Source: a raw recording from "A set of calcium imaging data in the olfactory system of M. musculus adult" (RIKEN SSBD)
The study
The authors use in vivo two-photon GCaMP imaging in adult mice to record sensory neuron cell bodies, their axon terminals in glomeruli, and mitral/tufted cells. They compare activity during nasal airflow and during odors at several dilutions.

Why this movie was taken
It is one of many trials in a series with guaiacol or acetophenone under periodic or continuous nasal airflow; it was not picked for what it shows. Here the odor is guaiacol 1:1000 with periodic airflow, one artificial sniff per 0.6 s. Odor, dilution, airflow and the structure imaged (mitral/tufted dendrites in glomeruli) are inferred, mainly from file labels. Both panels show the same 509 x 24 µm strip (0.66 µm per pixel). Top: GCaMP fluorescence, gray, brighter when calcium rises. Bottom: dF/F against the mean of 47-52 s, blurred by 4 µm; black no change, red +30%, yellow +80%, white +150% or more, blue -25%, cyan -50%. 207 frames, 0.106 s apart, each the mean of 3 scans, cover 47.0-68.8 s of a 76 s recording. Odor onset is not recorded; about 54 s is inferred from other trials. Motion and bleaching are not corrected, and detector offset is not subtracted.

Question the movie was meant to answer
Does fluorescence along the strip change with the sniff cycle or around the inferred odor time, and if so where, when and in which direction?

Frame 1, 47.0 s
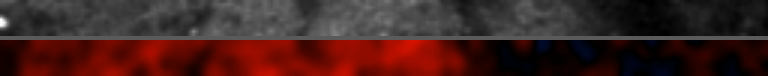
The strip probably crosses several glomeruli of the olfactory bulb, where mitral and tufted cells spread their apical dendritic tufts. Each glomerulus collects axons from sensory neurons sharing one odorant receptor. Those axons release glutamate onto the tufts, while periglomerular and short-axon cells add inhibition. Depolarization lets calcium into the dendrites, and GCaMP reports it with a lag of a tenth of a second or more. In other work, rhythmic air movement without odor drives sensory neurons, at least partly through their mechanosensitivity [PMC7378796], so clean air alone can drive the bulb in step with sniffing. The experiment asks how this airflow-locked input combines with odor input, which may excite some glomeruli and suppress others.

No odor is expected yet, but the artificial sniffs are running. The dendrites already differ along the strip: neuropil patches tens of micrometres wide, separated by darker gaps, probably correspond to glomeruli. Over roughly the first 60% of the strip, calcium signal sits about 13-19% above its 47-52 s mean, whereas the remainder is near its mean, including a patch with clear resting fluorescence. The raised region may be at the active phase of a sniff, or drifting down from a higher level; one frame cannot separate these. The small saturated spot at the edge could be a cell body or debris.

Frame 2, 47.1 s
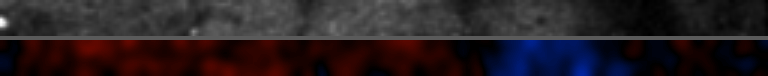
The dendrites along most of the strip lose calcium signal together within 0.1 s. Over the first 60%, dF/F falls from about 13-19% above the mean to about 5%. The next patch, with clear resting fluorescence, drops from near its mean to about 8% below it. The dim far end changes little.

This favours the falling phase of a short transient over the slow downward drift I considered earlier. Probably the tufts are repolarizing between sniffs as glutamate input wanes and local inhibition acts, while pumps and buffers clear calcium. The neighbouring patch may be at a different point in its cycle, or falling by a similar amount from a lower starting level.

Such a fast, shared drop could also come from slight tissue movement in depth, although the glomerular outlines stay in place. Only a repeat near 0.6 s would tie it to airflow.

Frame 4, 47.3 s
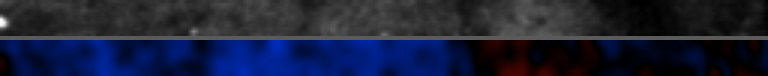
The glomerular patches are now out of step. In the first 60% of the strip, the tufts keep losing calcium, from about 5% above the mean to 5-9% below it and then, more slowly, to about 9-14% below. The neighbouring bright patch stays 8-9% below its mean at first, then rises within 0.1 s to slightly above it, while the dim far end stays near baseline.

The neighbouring patch is therefore probably at a different point in its cycle, which weakens my other idea that it was simply falling from a lower level. Its tufts may receive sensory input that peaks at another sniff phase, or they may be recovering from periglomerular inhibition as the other glomeruli quieten. The slowing decline elsewhere fits calcium clearance after input ends, limited by GCaMP's own decay.

Opposite changes argue against a uniform brightness artefact, but tissue movement in depth could still produce them. One rise does not yet show sniff locking.

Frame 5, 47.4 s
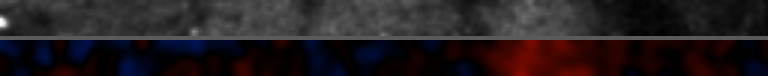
Calcium is now rising again in most of the strip's tufts, so a new round of excitation has probably begun. In the first 60% of the strip, the signal recovers within 0.1 s from about 9-14% below the mean to roughly the mean. The neighbouring patch climbs further, from slightly above its mean to about 11% above. The dim far end rises only slightly and unevenly.

The neighbouring patch turned upward one frame earlier, so the glomeruli look offset by about 0.1 s rather than opposed. This weakens my earlier suggestion that the patch recovers because the others quieten, since both now rise together. Its sensory neurons may respond earlier in the airflow, or its tufts may be less restrained by local inhibition.

Calcium entry through depolarized dendrites could explain so fast a rise. A shared rise could also come from tissue returning in depth, though the staggered start fits that less simply. The fall and recovery suit a 0.6 s cycle, but a full period has not passed.

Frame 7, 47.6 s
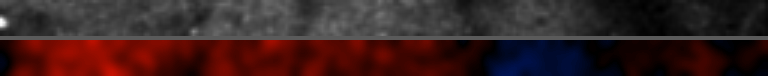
The tufts along the first 60% of the strip are again raised, completing one fall and recovery in about 0.6 s, the artificial sniff period. The recovery is uneven: the glomeruli farthest from the neighbouring patch reach about 16% above the mean, slightly more than at 47.0 s, whereas the middle ones reach only about 9%, half their earlier level. Most of the rise takes 0.1 s. This fits sensory input renewed by airflow, though one cycle cannot establish locking.

The neighbouring patch drops over the same interval from about 11% above its mean to roughly its mean, then 5% below. Its tufts thus peak at least 0.1 s earlier, which agrees with the earlier start of their rise. They may receive earlier, briefer input, or be inhibited by interneurons as the other glomeruli become active.

Sniff-locked tissue movement in depth may contribute to changes of this size. The dim far end stays weakly and unevenly raised.

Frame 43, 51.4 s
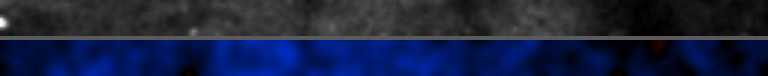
The glomerular tufts are still cycling with the artificial sniffs, in the same order as before. Over the latest cycle, calcium in the neighbouring patch rises first and reaches about 13% above its mean at 51.0 s. The glomeruli along the first 60% of the strip peak 0.1-0.2 s later, and both groups are below their means by 51.4 s. The patch's peaks at 47.4 and 51.0 s are 3.6 s apart, or six 0.6 s periods, with a peak in every cycle between, which strengthens airflow locking. The stable lead suggests a lasting difference in sensory input timing or local inhibition, though airflow-locked tissue movement in depth remains possible.

The glomeruli farthest from the patch now peak only about 6% above their mean, against 12-16% in several early cycles, while the middle ones (about 11%) and the patch keep their amplitude. With no odor expected yet, this may reflect receptor adaptation or presynaptic inhibition of sensory terminals. Local focus drift could also contribute, but uniform bleaching fits the selective loss poorly.

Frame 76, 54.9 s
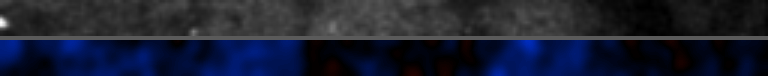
The airflow-locked cycle continues with its order intact, and the glomeruli show no clear odor response yet, although about 0.9 s has passed since the inferred onset. The neighbouring patch peaks about 11% above its mean at 54.6 s, again 3.6 s, or six sniff periods, after its 51.0 s peak. The other glomeruli follow near 54.7 s.

The first 60% of the strip, which I treated as one group, now splits during the fall. The middle glomeruli stay 12-13% above their mean through 54.8 s, then return to it. Those farther from the patch peak at only about 5% and are already 7-9% below by 54.9 s, with a sharp border between the groups that suggests separate glomeruli. In earlier cycles they mostly rose and fell together, so this may be cycle variation or slightly prolonged input to the middle tufts; whether odor contributes cannot be judged from one sniff.

The far glomeruli are within their usual clean-air trough, which lies 8-12% below the mean, so odor has not visibly suppressed them.

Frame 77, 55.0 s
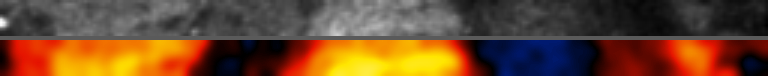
The tufts in at least two glomerular regions are now strongly excited, very probably the first clear guaiacol response, about 1 s after the inferred onset. Within 0.1 s, calcium rises from about 7% below the mean to about 60% above it in the glomeruli farthest from the neighbouring patch, and from near the mean to about 75% above it in the middle ones. Earlier sniff peaks stayed under 20%, and this rise falls where their cycle should be low. Odor-activated sensory neurons probably release glutamate in near synchrony, with external tufted cells perhaps amplifying it.

The response is selective. A gap between the two regions stays near baseline, a small site in the dim far end rises about 50%, and the neighbouring patch stays about 8% below its mean. That patch is near its usual trough, so inhibition is not yet shown. This spatial pattern argues against tissue movement as the main cause.

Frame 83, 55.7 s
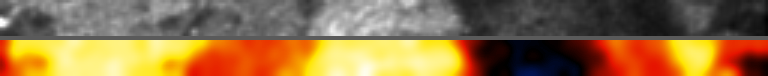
The guaiacol response grows into a full sniff-shaped burst. By 55.1-55.3 s, calcium in the far and middle glomeruli exceeds 150% above the mean in many places; the fluorescence itself puts the peaks near 160-180%. It holds until 55.4 s, falls to about 60-75% by 55.6 s, then climbs again to about 110-115%. Rises roughly 0.6-0.7 s apart suggest that each sniff delivers a new volley of odor-driven input before the tufts have cleared the last one.

The region between them was delayed, not unresponsive as its near-baseline signal at 55.0 s suggested. It reaches about 100% at 55.3-55.4 s and is still falling as the others rebound, so it may be a separate glomerulus with later input, or dendrites recruited by its neighbours.

The neighbouring patch now misses its airflow peak, due near 55.2 s: calcium instead sinks to about 17% below the mean at 55.4 s, deeper than its clean-air troughs of about 10%, then returns nearly to it by 55.6 s. Short-axon cells link many glomeruli and release GABA [PMC7304284], so active neighbours could inhibit it. Reduced glutamate input is at least as likely, because suppressed mitral/tufted calcium responses elsewhere nearly always came with suppressed glutamate signals [PMC8059884].

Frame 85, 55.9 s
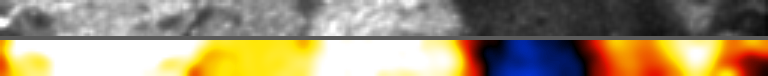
The second odor-driven volley reaches full strength. Calcium in the far and middle glomeruli climbs from about 110-115% to above 150% over the mean by 55.8 s; by 55.9 s the far tufts are still gaining while the middle ones already dim slightly. The region between them again lags, rising from about 45% to 85% and still gaining at 55.9 s. This repeated delay supports later input or recruitment by its neighbours. The small site in the dim far end also grows, from about 100% to 135%, so it probably belongs to another responsive glomerulus.

The neighbouring patch falls from near its mean to about 12% below it, just when its airflow peak was due at 55.8 s. It did the same near 55.2 s, so odor again takes away or displaces its sniff peak. The dip is only slightly deeper than a clean-air trough, so a shift in timing counts for as much as a loss of calcium. Inhibition by the active glomeruli with each volley is possible, and so is reduced or retimed sensory input. Movement in depth is less likely, since the dip follows the odor volley.

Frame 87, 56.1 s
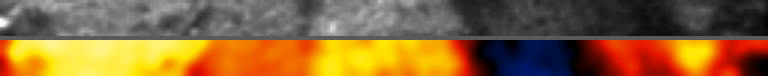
The second odor volley is ending, and the excited tufts are losing calcium quickly, probably because glutamate release wanes between sniffs while local inhibition and calcium clearance act. The middle glomeruli lead, falling from about 150% over the mean to about 120% at 56.0 s and 70% at 56.1 s. The far group is still near 145% at 56.0 s, then drops to just under 100%. In clean air the two usually peaked together, and in the last sniff before the response the middle tufts held calcium longer, so odor has probably moved the middle group's input or inhibition earlier, although the far group's higher peak may also delay its fall. The region between them, late to rise, now falls with the others, from about 75% to 50%.

The neighbouring patch stays about 13% below its mean at 56.0 s, then recovers to roughly 6% below as the others decline. It also recovered after the first volley, which fits inhibition driven by active glomeruli, though reduced or retimed sensory input could look the same.

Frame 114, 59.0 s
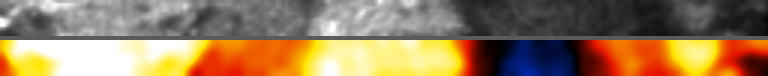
The guaiacol response persists about 5 s after the inferred onset, still paced by airflow, but its glomeruli no longer behave alike. The far and middle tufts still reach about 150-160% above their mean with each sniff and fall only to about 40-60% between sniffs, so odor input probably continues without complete calcium clearance. Their peaks have declined only slightly since the first volley. The region between them has weakened far more, from about 108% in the first volley to just under 50%, returning nearly to its mean by 58.6 s. Its sensory input may have adapted, or inhibition grown.

The middle tufts start rising at 58.6 s while the far ones still fall, and they also decline first. This makes a true timing lead likelier than an effect of the far group's higher peak.

The neighbouring patch reaches 10-13% above its mean at 58.5-58.6 s, about 0.2 s before its clean-air schedule, then sinks to about 8% below by 59.0 s as the others peak. That is no deeper than its clean-air trough. My earlier "suppression" is therefore now mainly a shifted sniff response, with a real drop limited to the first volleys. Volley-driven inhibition fits, but altered sensory timing could do the same.

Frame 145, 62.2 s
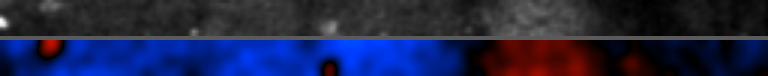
The guaiacol response has ended between 59.0 and 62.2 s, probably because odor delivery stopped, and the balance among glomeruli has reversed. The last volley fades from about 60.9 s. As it does, the neighbouring patch rebounds to about 36% above its mean at 61.2 s, its highest level so far. The far and middle tufts, which exceeded 150% above their mean, then stay about 10-20% below it throughout the sniff, with almost no airflow rhythm left in the middle group. The region between them still follows airflow, from about 20% below to 6% below. Adapted sensory neurons, presynaptic inhibition or an afterhyperpolarization could explain this undershoot.

The neighbouring patch now cycles from about its mean to 27% above, more than in clean air. Its peaks at 61.2 and 61.8 s are back on its pre-odor schedule, and the region between again follows 0.1-0.2 s later. The odor phase shift was thus reversible, and the patch was probably released from inhibition or regained sensory input. Its gain makes uniform bleaching unlikely, though focus drift remains possible.

Small round spots within the suppressed glomeruli remain raised but fade steadily, perhaps cell bodies clearing odor-evoked calcium more slowly than thin dendrites.

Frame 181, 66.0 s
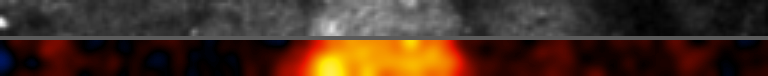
The tufts of the middle glomeruli have moved from a silent undershoot to strongly amplified airflow responses. At 62.2 s their calcium sat about 20% below the mean with little rhythm. The first sniff response returns at 62.5 s, already about 20% above the mean, and grows over successive sniffs to 46%, 58% and, by 64.3 s, 63%. It then holds: calcium peaks near 65% at 65.5 s, falls nearly to the mean by 65.8 s and climbs again by 66.0 s. Clean-air peaks were under 20%. Recovery from adaptation or presynaptic inhibition, followed by overshooting excitability, could explain this; lingering odor acting on sensitive receptors, or a further odor delivery, is also possible. An acetophenone trial of the same series shows a similar return about 1.5 s after odor, so it is not peculiar to guaiacol.

The gain is selective. The far group recovers only to cycling from about 12% below to 3-8% above its mean, and the region between stays lower. The neighbouring patch, still on schedule, settles from peaks above 20% to about 16% near 65.9 s, close to its clean-air range. The sharp glomerular border makes focus drift unlikely.

The round spot in the middle group still exceeds its mean by about 30% at the trough, fitting a slow-clearing cell body, but it now rises with each sniff.

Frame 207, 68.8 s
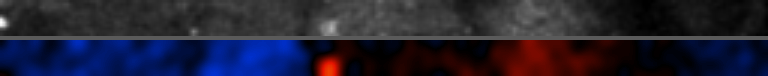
The middle tufts keep their amplified airflow response to the end of the movie, while the other glomeruli are close to their pre-odor rhythm. Calcium in the middle group jumps from about 8% above the mean to about 50% within 0.1 s, peaks near 64% at 68.5 s, then clears to the mean by 68.8 s. That peak falls 3.0 s, or five sniffs, after the one at 65.5 s, with no clear loss. Stronger excitation per sniff therefore seems likelier than calcium accumulation.

The neighbouring patch still leads by 0.1-0.2 s, peaking near 15% at 68.3-68.4 s, as it did in clean air. The middle group's timing is also close to its clean-air phase, which favours lasting post-odor gain over a new full odor delivery, though weak residual guaiacol remains possible.

The far group swings only from about 10% below to 7% above its mean, and the region between stays lower. The round spot rises with each sniff from about 35-40% above to nearly 100%, so the probable cell body is still driven, not merely clearing calcium.

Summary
Odorant-receptor neurons excite mitral/tufted dendrites within glomeruli, local interneurons shape that input, and GCaMP reports the resulting dendritic calcium. From 47.0 to 54.9 s, before any clear odor response, the glomeruli cycled every 0.6 s. A patch next to the middle glomeruli peaked about 0.15 s before the others, and the far group's cycles weakened with time.

At 55.0 s the far and middle glomeruli and a small site in the dim end were suddenly excited, and the region between followed 0.1-0.2 s later. Ten volleys then recurred with the sniffs, fading after 60.9 s, so odor input lasted about 6 s. Peaks in the far, middle and dim-end glomeruli declined only 13-17%, whereas the region between lost over half. The early-peaking patch missed its usual peaks, dipping to 17% below its mean in the first volley but only about 8% in later ones, no deeper than its clean-air troughs. Odor thus mainly displaced its sniff response, by about 0.2 s.

As odor ended the patch rebounded to 36% above its mean at 61.2 s and returned to its clean-air schedule, while the far and middle tufts sank 10-20% below theirs. From 62.5 s the middle tufts alone developed amplified sniff responses, growing to peaks of 60-65% by 64.3 s and lasting to the end.

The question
Yes; the movie answers clearly for the odor period and for clean air. Before odor, fluorescence follows the sniff cycle: most glomeruli swing about 10-15% either side of the mean in a stable order (47.0-47.6, 51.0 and 54.6 s). This rhythm is absent from a guaiacol trial of the same series with continuous airflow, so it depends on pulsed air. Near the inferred odor time, the far and middle glomeruli and the dim-end site increase strongly (55.0, 55.8 and 59.0 s), while the neighbouring patch decreases at its usual peak phase (55.2 and 55.8 s).

Lateral movement at the sniff rate is only about 0.1 µm, but movement in depth cannot be measured and could contribute to the small clean-air cycles. It is an unlikely cause of the patch's odor dips, which also follow odor bursts under continuous airflow. Values above 150% are clipped in the dF/F panel, unsubtracted detector offset makes amplitudes hard to compare between regions, and onset is only inferred.

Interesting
1. The middle tufts gain airflow responses after odor, from 9-19% peaks in clean air to 60-65%, following an undershoot of 1-1.5 s. An acetophenone trial in the same series shows the same delay and size; with guaiacol under continuous airflow there is only a slow rise of about 8% without a rhythm. The gain therefore needs pulsed air and is not peculiar to guaiacol. This could be post-odor plasticity or residual odor carried by each pulse. I am confident of the gain but unsure of its cause. Measuring odor at the nose and imaging sensory terminals in the same glomeruli would separate these.

2. The neighbouring patch loses its normal sniff peak during odor, reaches 10-13% above its mean between volleys (58.5-58.6 s), and rebounds afterwards. Volley-timed inhibition through short-axon cells could shift its phase, but in other work suppressed mitral/tufted calcium nearly always came with reduced glutamate input [PMC8059884]. I am confident of the shift, not of the mechanism. Imaging glutamate release onto the patch while blocking GABA receptors locally would test it.

3. The region between responds late and weakens from about 108% to 40% by the last volleys, while the dim-end site holds its bursts. It may receive lower-affinity, adapting input or spread from its neighbours. I am confident of the difference. Dilution series with sensory-terminal imaging would distinguish these.

